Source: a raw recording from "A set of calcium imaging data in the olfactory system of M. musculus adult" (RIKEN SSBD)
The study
In vivo two-photon GCaMP imaging of sensory neuron cell bodies, their axon terminals in glomeruli, and mitral/tufted cell dendrites and cell bodies. Activity is compared during nasal airflow (natural breathing, artificial sniffing or continuous flow) and during odors at several dilutions.

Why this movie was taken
It is one recording of many, not chosen for what it shows. A living, tracheotomized mouse expresses the calcium indicator GCaMP3 in mitral/tufted cells (dendrites in glomeruli, inferred). The odor is octylamine 1:100 (inferred from the file label), given for 12 s; onset at about 55 s is inferred, not recorded. Artificial sniffing, one cycle per 0.6 s, is also inferred. Both panels show the same 509 x 24 µm strip, 0.66 µm per pixel. Top: gray fluorescence, lightly smoothed. Bottom: dF/F against the mean of 48-53 s, blurred by 4 µm: black no change, red +30%, yellow +80%, white +150% or more, blue -25%, cyan -50%. Detector offset was not subtracted. The 264 frames, 0.106 s apart, each average 3 scans and cover 48.0-75.9 s of an 81 s recording. Motion and bleaching are uncorrected, so movement can mimic signal changes.

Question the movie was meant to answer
Does mitral/tufted cell fluorescence change around the odor exposure or with the sniff cycle, and if so where and when?

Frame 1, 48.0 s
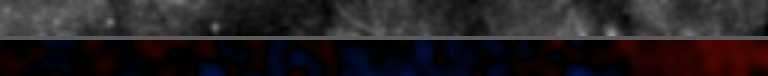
Mitral and tufted cells, the olfactory bulb's output neurons, are at rest here before the inferred odor time, and one region is slightly more active than its own average. Each cell typically sends an apical dendrite into one glomerulus, where sensory axons carrying the same odorant receptor release glamutate onto it, while periglomerular and short-axon cells regulate and inhibit that input. Depolarization and spiking admit calcium, which GCaMP3 reports as brighter fluorescence, though too slowly to resolve single spikes. The patches of brighter neuropil, with fine strands running through them, are probably dendritic tufts in several neighboring glomeruli; the darker gaps are probably borders or vessels, and the few compact bright spots could be cell bodies or dendrites in cross-section.

Airflow alone can drive sensory neurons, partly through their mechanosensitivity, so calcium may follow each 0.6 s sniff even without odor. Octylamine, an amine, should then recruit only glomeruli whose receptors bind it, and may suppress others through inhibition.

Most of the tissue now sits near baseline with weak, mixed deviations, but the neuropil at one end of the strip is raised by roughly 5-10%; true fractional changes are larger, because the detector offset is still in the signal. That breadth suggests a shared glomerular input, perhaps sniff-driven or spontaneous, although one frame cannot exclude tissue movement.

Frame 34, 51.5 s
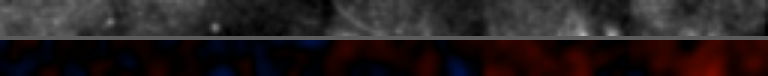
Before the inferred odor time, mitral/tufted dendrites in two neighboring patches of neuropil, probably separate glomeruli, already fire together in a regular rhythm, about once every 0.6 s. Calcium in the end patch and its neighbor rises and falls in step, from roughly 7% below reference to 6-9% above it, with crests near 48.6, 49.8, 50.4 and 51.0 s and a weaker one near 49.2 s. The patches differ a little in strength from cycle to cycle, but not in timing. The middle patch, the far-end patch and the dim stretch between them show no such pulse, while strands and compact spots stay in place, so calcium entry explains the rhythm far better than movement.

The period matches the inferred artificial sniff, so each cycle of nasal airflow probably drives the sensory neurons of these two glomeruli, partly through their mechanosensitivity, and dendrites exciting one another within a glomerulus may amplify it. Airflow was not recorded, so an intrinsic bulb rhythm is not excluded. The confinement to two patches suggests that receptor identity decides which glomeruli respond to airflow, although a response below the noise elsewhere is possible.

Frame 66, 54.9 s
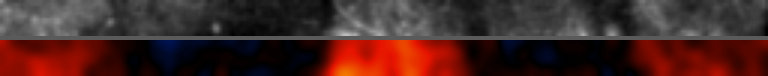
Mitral/tufted dendrites in three separate patches of neuropil load with calcium almost together, within about 0.1 s, probably as the first octylamine reaches the nose. The middle patch, at baseline until 54.7 s, leads, barely lifting at 54.8 s and standing 25-40% up at 54.9 s. The far-end patch, until now only flickering, is up about 20% and the bursting end about 13%. The patch between the middle and the bursting end is still at baseline. Strands and compact spots hold their places and the rise stops at patch borders, so movement is unlikely.

The lead of the middle patch fits sensory neurons that reach threshold earlier within a sniff, as expected if receptors differ in affinity for the amine. The middle and far-end patches had no airflow rhythm beforehand, and the bursting end rises just when its regular pulse should be at its trough, so an ordinary airflow burst does not explain this event, although odor onset is inferred.

Until then the two rhythmic patches kept pulsing about every 0.6 s, with troughs 5-9% below reference and the last crest near 54.6 s, so they neither paused nor showed inhibition.

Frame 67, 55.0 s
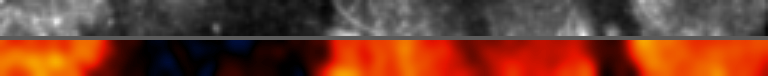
Mitral/tufted calcium rises steeply and spreads to a fourth patch within one frame, about 0.1 s, as expected if sensory axons are delivering a strong, nearly synchronous volley. The far-end patch climbs from about 20% to 50% and the bursting end from 13% to 45%, while the middle patch, first to respond strongly, gains only about 10%. The patch between it and the bursting end jumps from baseline to about 25-30%, at the moment its regular 0.6 s pulse was due, so odor input probably arrives there on the same sniff phase as its airflow input, slightly later than in the middle patch. Weaker or later receptor drive, or initial glomerular inhibition, could explain that lag.

The dim stretch between the far-end and middle patches stays near baseline, and the dark gap beside the bursting end rises only to about 8%. Together with strands and spots holding their places, this argues against movement or a field-wide brightness change. The dim stretch's glomeruli may be insensitive to the amine, or it may contain little labeled dendrite. The breadth, including patches that had ignored airflow until now, strengthens the case for odor arrival.

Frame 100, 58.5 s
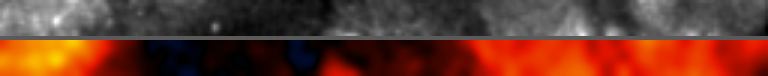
Mitral/tufted cells in all four responding patches fire one burst per sniff-like cycle as the response passes its peak and begins to decline under the inferred odor. Calcium crests about every 0.6 s, highest at 55.7-55.9 s: about 135-140% in the far-end patch, 90% in the bursting end and 80-85% in its neighbor. By 58.5 s they are near 60%, 35% and 35%, but that is a trough; the crest at 58.2 s still reached about 75%, 60% and 70%. The middle patch peaks near 45% at 55.6 s, then shrinks with every cycle to crests of about 15% and almost to baseline between them, except for one spot at its border. Its crests come 0.1-0.15 s before the neighbor's each time, which fits a shorter response latency within the sniff; inhalation-linked input latencies also vary in other work [PMC8059884].

Since bleaching would not single out one patch, the middle glomerulus probably loses its drive through receptor-neuron adaptation, periglomerular feedback or lateral inhibition.

The dark gap beside the bursting end responds slowly, reaching about 35-40% only by 57-57.7 s and still near 30%, with little pulsing. This suggests slower calcium in a cell body or dendrite rather than light scattered from its pulsing neighbors. The dim stretch rises by at most 8% and fades over about 3 s.

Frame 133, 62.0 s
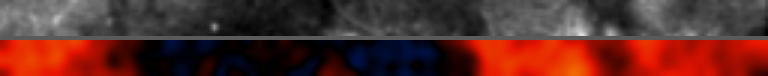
Mitral/tufted cells keep bursting about every 0.6 s while the standing calcium beneath the bursts declines at a glomerulus-specific rate under the inferred odor. Crests fall from about 68% to 43% in the far-end patch, from 65% to 55% in the patch beside the bursting end and from 52% to 43% in the bursting end, with troughs near 25-35% in the last two. The swing stays large there, about 20-30%, so sensory axons probably still deliver a volley each sniff. The far-end patch pulses by only about 10%, and receptor adaptation or local inhibition weakens its response most.

The middle patch's own bursts shrink from about 10% to nothing clear, and its average slips below reference after about 61.5 s, to 3-4% below at 62.0 s, while its border spot fades to roughly 10%. This may be a loss of ongoing excitatory drive or inhibition by periglomerular or short-axon circuits excited by active neighbors. Bleaching or slight focus drift could contribute to so small a dip.

The dark gap beside the bursting end falls steadily from about 30% to 15% with little rhythm, so its calcium is not simply out-of-focus light from the strongly pulsing patches beside it.

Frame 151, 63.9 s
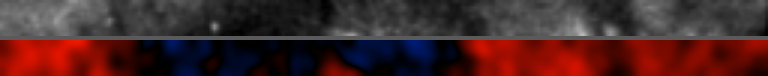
Mitral/tufted cells in the bursting end and its neighboring patch continue to fire rhythmic, nearly synchronous bursts, most likely one per artificial sniff. Calcium peaks near 62.4, 63.0 and 63.6 s, swinging between roughly 15-20% and 40% in the bursting end and between 20-25% and 45-50% in its neighbor. The spacing of about 0.6 s fits the inferred cycle, although airflow was not recorded. Each sniff probably delivers a fresh volley from odor- or airflow-driven sensory neurons, and glomerular inhibition may help end it. Movement is unlikely, because strands stay in place and the dark gap between these two patches swings by only a few percent.

The far-end patch pulses weakly in step, by about 5-8%, while sinking to about 25%, so its drive or inhibition is probably less phasic. The middle patch sits about 3-5% below reference with a ripple of only 2-4%, crests just ahead of the others, so some sniff-timed input probably still reaches it; its border spot is still raised by about 15%.

The dimness of the two bursting patches at 63.9 s is a trough, not response decay.

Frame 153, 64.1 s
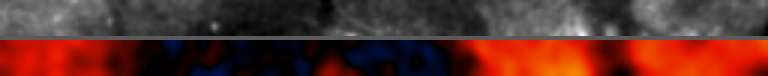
Mitral/tufted dendrites in the bursting end and its neighboring patch begin another burst on the schedule set by the earlier ones, strengthening the case for sniff-driven input. Both start rising together, and within about 0.2 s calcium climbs from roughly 15% to 35% in the bursting end and from about 20% to 40% in its neighbor. The last peak was at 63.6 s, so this burst should be at or near its crest.

Such a steep rise across whole patches suggests a synchronized sensory volley, probably reinforced by glutamate spillover and electrical coupling among dendrites of the same glomerulus. These two patches already pulsed in step before the inferred odor, with swings about half as large or less, so odor has probably strengthened an existing airflow-timed drive rather than created the rhythm.

The far-end patch stays near 25%, and the dark gap between the bursting patches remains low, which argues against a field-wide brightness change. The middle patch's dip becomes shallower by 2-3%, within its usual small ripple, so release from inhibition cannot be claimed.

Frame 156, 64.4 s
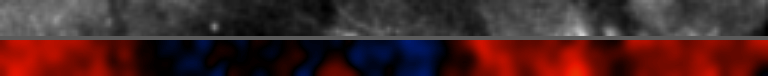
Mitral/tufted dendrites in the bursting end and its neighboring patch finish this burst and enter the trough before the next. Calcium holds its peak of about 35-40% at 64.1-64.2 s, then falls fastest around 64.3-64.4 s, reaching roughly 15% in the bursting end and 20% in its neighbor. Its timing extends the roughly 0.6 s rhythm.

GCaMP3 signal usually fades over a few tenths of a second, so a fall this quick suggests that excitation drops sharply between bursts. Sensory input probably wanes as each sniff ends, perhaps helped by periglomerular inhibition and presynaptic inhibition of the receptor axons.

The far-end patch slips from about 26% to 21%, consistent with its weaker phasic drive. The middle patch is back to about 5% below reference, so its shallower dip at 64.1 s was not sustained release from inhibition.

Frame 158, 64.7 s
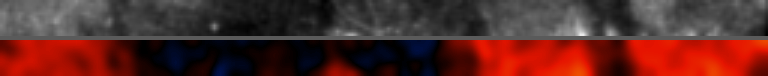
Mitral/tufted dendrites in the bursting end and its neighboring patch fire the next burst, about 0.6 s after the last one began, so their sensory drive still renews itself each cycle roughly 9-10 s into the inferred odor. Both patches stay in the trough through 64.5 s, near 15% and 20%, then jump together to about 30% within one frame, probably short of the crest.

A rise this abrupt fits a brief synchronized volley, with calcium and GCaMP3 clearance shaping the fall that follows. Sensory axons and their synapses probably recover enough between sniffs to release glutamate again. Because the tracheotomy separates lung breathing from nasal airflow, the artificial sniff is the likelier pacemaker, though intrinsic bulb rhythms are not excluded.

The gap between the two patches stays low and strands hold position, so movement remains unlikely. The far-end patch gains a few percent, and the middle patch returns briefly to within 1% of reference, ahead of its neighbors' crest, in keeping with its small, early ripple.

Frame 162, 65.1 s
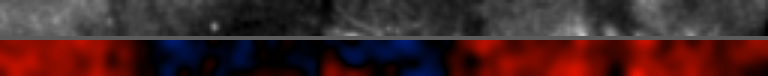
Mitral/tufted dendrites in the bursting end and its neighboring patch complete another burst and return to the trough, so each cycle of excitation is still being both renewed and cut short. Calcium crests at 64.8 s, near 36% in both, eases slightly over one more frame, then drops within about 0.2 s to roughly 15% in each. The crest comes about 0.6 s after the previous one, again fitting sniff-driven volleys. The troughs stay above reference, probably because calcium and GCaMP3 do not clear fully between bursts, though weak firing could contribute.

The far-end patch also pulses in step, from about 23% to 27% and back to 20%. This suggests a shared pacemaker whose rhythm is weaker in this glomerulus, rather than absent.

The middle patch deepens from about 1% to 5% below reference as its neighbors crest and fall. Because that small ripple recurs each cycle and leads its neighbors' bursts by about 0.14 s, it looks more like faint, early sniff-timed input of its own than inhibition triggered by them.

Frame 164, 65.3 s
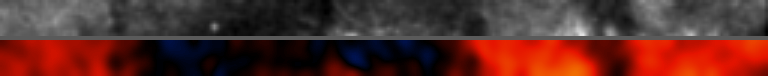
Mitral/tufted dendrites in the bursting end and its neighboring patch launch the next burst, again about 0.6 s after the last one began. Calcium lifts by about 5% at 65.2 s, then climbs within one frame to about 31% in the end patch and 35% in its neighbor. Both rise across their whole width with no visible spread from one to the other, which fits a shared sensory volley better than one glomerulus exciting the next, though 0.1 s frames could miss a short delay.

This rise already approaches the last crest, so about 10 s into the inferred odor these two glomeruli show little cycle-to-cycle loss of phasic drive. Receptor adaptation and synaptic depression have probably come close to a balance with recovery between sniffs.

The far-end patch gains only a few percent, to about 22%. The middle patch remains slightly below reference, and the gap between the bursting patches stays low.

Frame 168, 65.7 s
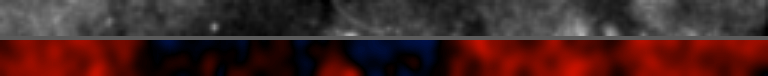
Mitral/tufted dendrites in the bursting end and its neighboring patch crest once more and fall back together, so the sniff-like drive and its cut-off persist about 10 s into the inferred odor. Calcium peaks at 65.4 s, about 35% in the end patch and 40% in its neighbor, eases to just over 30% at 65.5 s, then drops by about 10% in the next frame and reaches roughly 15% in both at 65.7 s. Six crests from 62.4 s are spaced about 0.6 s apart, a regularity that favors an external airflow pacemaker over spontaneous bursting.

Over those cycles both crests and troughs sink, by about 8-10% in the neighbor and 5-6% in the end patch, while each swing keeps its size of 20-25%. The phasic volley is therefore preserved on a slowly falling base, perhaps because a tonic component adapts or residual calcium clears.

The far-end patch slips from about 22% to 17%. The gap between the bursting patches stays low throughout. The middle patch remains about 3-4% below reference, so any suppression there is sustained rather than tied to each burst.

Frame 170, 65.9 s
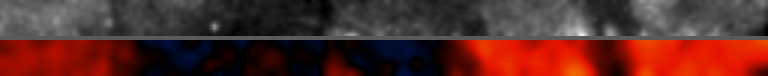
Mitral/tufted dendrites in the bursting end and its neighboring patch fire again about 0.6 s after the previous burst began, so the cycle persists nearly 11 s into the inferred odor. Calcium climbs from the trough to about 22-24% in both by 65.8 s, then to roughly 32% in both at 65.9 s, and may not have crested.

This rise spans two frames, whereas some earlier ones took one. That does not necessarily mean a slower volley: the cycle is not a whole number of frames, so each frame probably catches a different phase of the rise. The two patches rise together, with no sign that one recruits the other.

The far-end patch lifts by only about 3%, to 20%, so its coupling to the rhythm remains weak. The middle patch's shallow dip persists, and the gap between the bursting patches stays low, again arguing against a field-wide brightness change.

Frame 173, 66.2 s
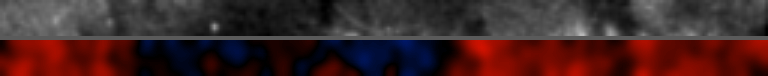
Mitral/tufted dendrites in the bursting end and its neighboring patch pass their crest and drop back into the trough, ending this burst on the usual schedule about 11 s into the inferred odor. Calcium holds near 31-33% through 66.0 s, so the burst was already at its crest at 65.9 s. It eases to about 25% at 66.1 s, then falls to roughly 13% in the end patch and 16% in its neighbor. A plateau, decline and then sharper fall suggest that residual excitation briefly offsets clearance before sensory input wanes, probably with glomerular inhibition helping.

The crest is slightly lower than the previous one, most clearly in the neighbor, as its slowly sinking base would predict; one cycle cannot establish fading drive.

The far-end patch slips from about 20% to 16%. The middle patch deepens from about 2% to 5% below reference from 66.0 s, but this is the falling half of the small ripple seen in earlier cycles, so inhibition triggered by the active neighbors remains unproven.

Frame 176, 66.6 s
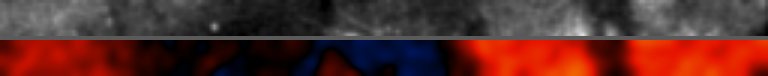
Mitral/tufted dendrites in the bursting end and its neighboring patch stay in the trough through 66.4 s, then fire another burst of the usual size, over 11 s into the inferred odor. Calcium climbs from about 13-15% to 25% at 66.5 s and to roughly 33% in both at 66.6 s, about 0.6 s after the last rise. That matches the previous crest, so drive has not faded further over this cycle. Sensory terminals and their synapses therefore still seem to recover between sniffs.

The two patches rise level with each other, which again favors a shared input over one recruiting the other. The gap between them remains low, as expected for local calcium entry.

The far-end patch rises only from about 16% to 21%. The middle patch stays about 3-6% below reference as its neighbors fire, with its border spot only slightly raised, again fitting sustained rather than burst-linked suppression. The dim stretch sits at about baseline, within its flicker.

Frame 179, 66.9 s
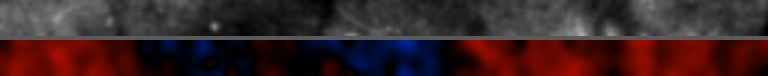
Mitral/tufted dendrites in the bursting end and its neighboring patch complete another burst and empty back into the trough, just before the inferred odor end near 67 s. Calcium holds near 31-33% through 66.7 s, falls to about 19% in the end patch and 24% in its neighbor at 66.8 s, and reaches roughly 11-13% in both at 66.9 s. This is the usual spacing and quick cut-off, so the fall alone does not signal odor withdrawal.

The neighbor's troughs have sunk from about 25% near 63 s to 13%, and its crests from about 48% to 34%, so the swing has shrunk little. Phasic drive therefore seems to outlast a slower component, perhaps tonic firing weakened by receptor adaptation, or residual calcium; bleaching could contribute.

The far-end patch eases from about 21% to 15%, a weak fall in step with the others. The middle patch stays about 5% below reference. The dim stretch stays at baseline, so it shows no suppression.

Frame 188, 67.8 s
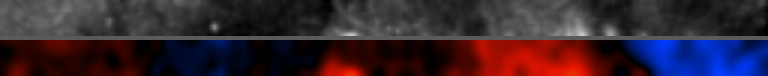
Mitral/tufted dendrites in the bursting end abruptly stop bursting around the inferred odor end near 67 s, while those in its neighbor keep the sniff-like rhythm. The end patch misses the burst due near 67.2 s and instead sinks, quickly at first, to just under 20% below reference by 67.8 s. The neighbor crests near 23% at 67.2 s, falls almost to baseline at 67.5 s and rises again to about 24% at 67.8 s. Continued airflow or lingering odor probably still drives it, whereas the end glomerulus has probably lost its odor drive and, unexpectedly, its airflow response too. The end patch falls well past its pre-odor troughs of 7-9% below reference, so ongoing firing or standing calcium has been lost along with the bursts; reduced glutamate release, inhibition or after-hyperpolarization could each do this.

The middle patch recovers from its dip to baseline by 67.4 s and edges above it, and its border spot climbs to roughly 25-30%. This fits release from sustained suppression and argues against bleaching as the dip's main cause. The far-end patch fades to about 6%, consistent with waning odor drive.

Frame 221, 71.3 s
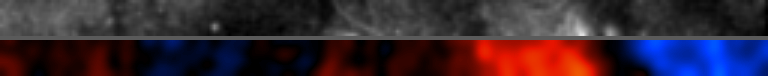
Mitral/tufted cells settle into opposite after-states once the inferred odor has ended. Dendrites in the bursting end's neighbor strengthen rather than recover, and still pulse about every 0.6 s: crests climb from about 24% at 67.8 s to 30-35%, while troughs stay near 22-28%, with a hotter spot near the dark gap. The swing is about half that during odor, so a tonic component has grown while the phasic one has weakened. Lingering amine, continued airflow drive or reduced inhibition could sustain this.

The bursting end stays about 20% below reference for over 3 s, without a pulse. Brief after-hyperpolarization is therefore unlikely on its own; lost sensory drive, or lasting inhibition perhaps fed by its active neighbor, fits better. In other work, suppressed mitral/tufted calcium usually goes with reduced glutamate input rather than lateral inhibition [PMC8059884], which favors lost drive. Bleaching would not spare that neighbor, and the same drop in three other recordings of this field makes chance focus drift unlikely.

The middle patch rises weakly to about 7-9% at 68.2-69.1 s, then eases to 3-5%, possibly a small rebound, while its border spot fades to about 10%. The far-end patch lingers at 5-9%, and the dim stretch only flickers.

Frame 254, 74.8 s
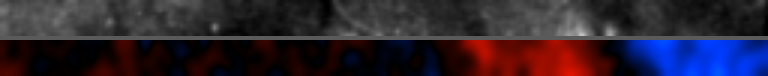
Mitral/tufted cells in the bursting end's neighbor begin to lose their after-odor excitation while still pulsing in a sniff-like rhythm, and those in the bursting end remain suppressed. The neighbor's crests fall from about 36% at 71.6 s to 29% at 72.8 and 74.0 s and 24% at 74.7 s, and its troughs sink from about 25% to 12% at 74.4 s; the hotter spot near the dark gap fades too. Because crests and troughs both fall, this is a genuine decline and not only a matter of burst phase. Clearing of residual amine or adaptation of its receptor neurons probably weakens the tonic drive.

The bursting end stays about 20-22% below reference, now for 7 s. Its failure to recover as its neighbor wanes is hard to square with inhibition fed by that neighbor. Lost sensory drive or slower, longer-lasting inhibition fits better.

The middle patch returns to baseline and the far-end patch nearly so, as expected if their odor drive has ended.

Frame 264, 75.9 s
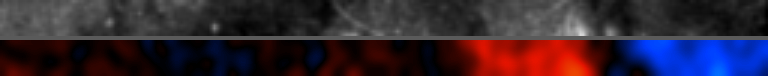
Mitral/tufted dendrites in the bursting end's neighbor still pulse in a sniff-like rhythm about 9 s after the inferred odor end. Calcium there dips to about 12-14% at 74.9-75.1 s, jumps across the patch to 24-28% by 75.3 s, dips again to about 15% at 75.6 s and climbs back to 27-28% by 75.9 s. Troughs 0.6-0.7 s apart fit the 0.6 s cycle, and these crests recover slightly from the 24% at 74.7 s, so the loss of excitation is slow and uneven. The swings, about 13-15%, are smaller than during odor and close to those before it, as expected if airflow is again the main phasic drive, with residual amine perhaps adding a raised base.

The bursting end stays about 22% below reference without a matching pulse. Since it pulsed with the same rhythm before the odor, its airflow-driven input or responsiveness has not recovered. The other patches only flicker near baseline, consistent with their odor drive having ended.

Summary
Mitral and tufted cells receive glutamate from sensory axons in glomeruli, where local interneurons limit their excitation. GCaMP3 reports the resulting calcium, here in patches that are probably separate glomeruli. Before the inferred odor, the end patch and its neighbor already pulse in step about every 0.6 s, by about 13% from trough to crest. At 54.9-55.0 s four patches brighten within about 0.2 s, the middle one first, reaching about 45% (middle), 85% (neighbor), 90% (bursting end) and 135-140% (far end) by 55.6-55.9 s. All four then burst once per cycle. The middle patch loses its response over about 4 s and sits 3-5% below reference from about 62 s to 67.2 s, the far-end patch declines slowly, and the bursting end and its neighbor keep swings of about 20-25% on a sinking base. Near 67 s the bursting end stops and sinks to about 20% below reference until 75.9 s. Its neighbor stays excited and still pulses, while the middle and far-end patches return to or near baseline.

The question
Yes for timing, with the cause inferred. Fluorescence clearly changes around the inferred exposure: both ends and the bursting end's neighbor are raised at 62.0 s, while the middle patch is slightly below reference. At 75.9 s the neighbor remains raised and the bursting end is suppressed. Changes confined to patches, with strands holding position and no lateral movement above about 0.1 µm at the sniff period, favor calcium over movement. A 0.6 s cycle is present in the bursting end and its neighbor before and during odor, continues in the neighbor alone afterward, is weaker in the far-end patch during odor, and appears in the middle patch mainly in the first 4 s of odor. Three other recordings of this field with the same odor show the same sequence, with onset at 54.9-55.5 s and offset about 12 s later. Neither odor timing nor airflow was recorded and no blank-air trial was examined, so attributing these changes to octylamine or sniffing remains inference.

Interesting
1. The bursting end stays about 20% below reference for about 8 s and loses its airflow-like pulse while its neighbor keeps pulsing. The drop recurs in three other recordings (17-23% below reference), so focus drift is unlikely. Its input may be depressed, or long-lasting inhibition may hold it down. Axon-terminal imaging and GABA-receptor blockers could separate these.

2. The middle patch responds first, and its crests lead its neighbor's by about 0.14 s in each cycle of odor, in all four recordings. It then dips and recovers near the odor end. The lead suggests a glomerulus-specific latency within the sniff; the dip, only 3-5%, could be lost excitatory drive or inhibition. Comparing axon input with dendritic calcium, with and without GABA blockade, would test it.

3. The two bursting patches share one rhythm before and during odor, and odor enlarges the swings without a clear shift in their timing, so it probably adds to an airflow-timed drive. Confidence is good for the rhythm, moderate for airflow as its source. Recording airflow while changing sniff rate, with blank-air trials, would show whether bursts follow.

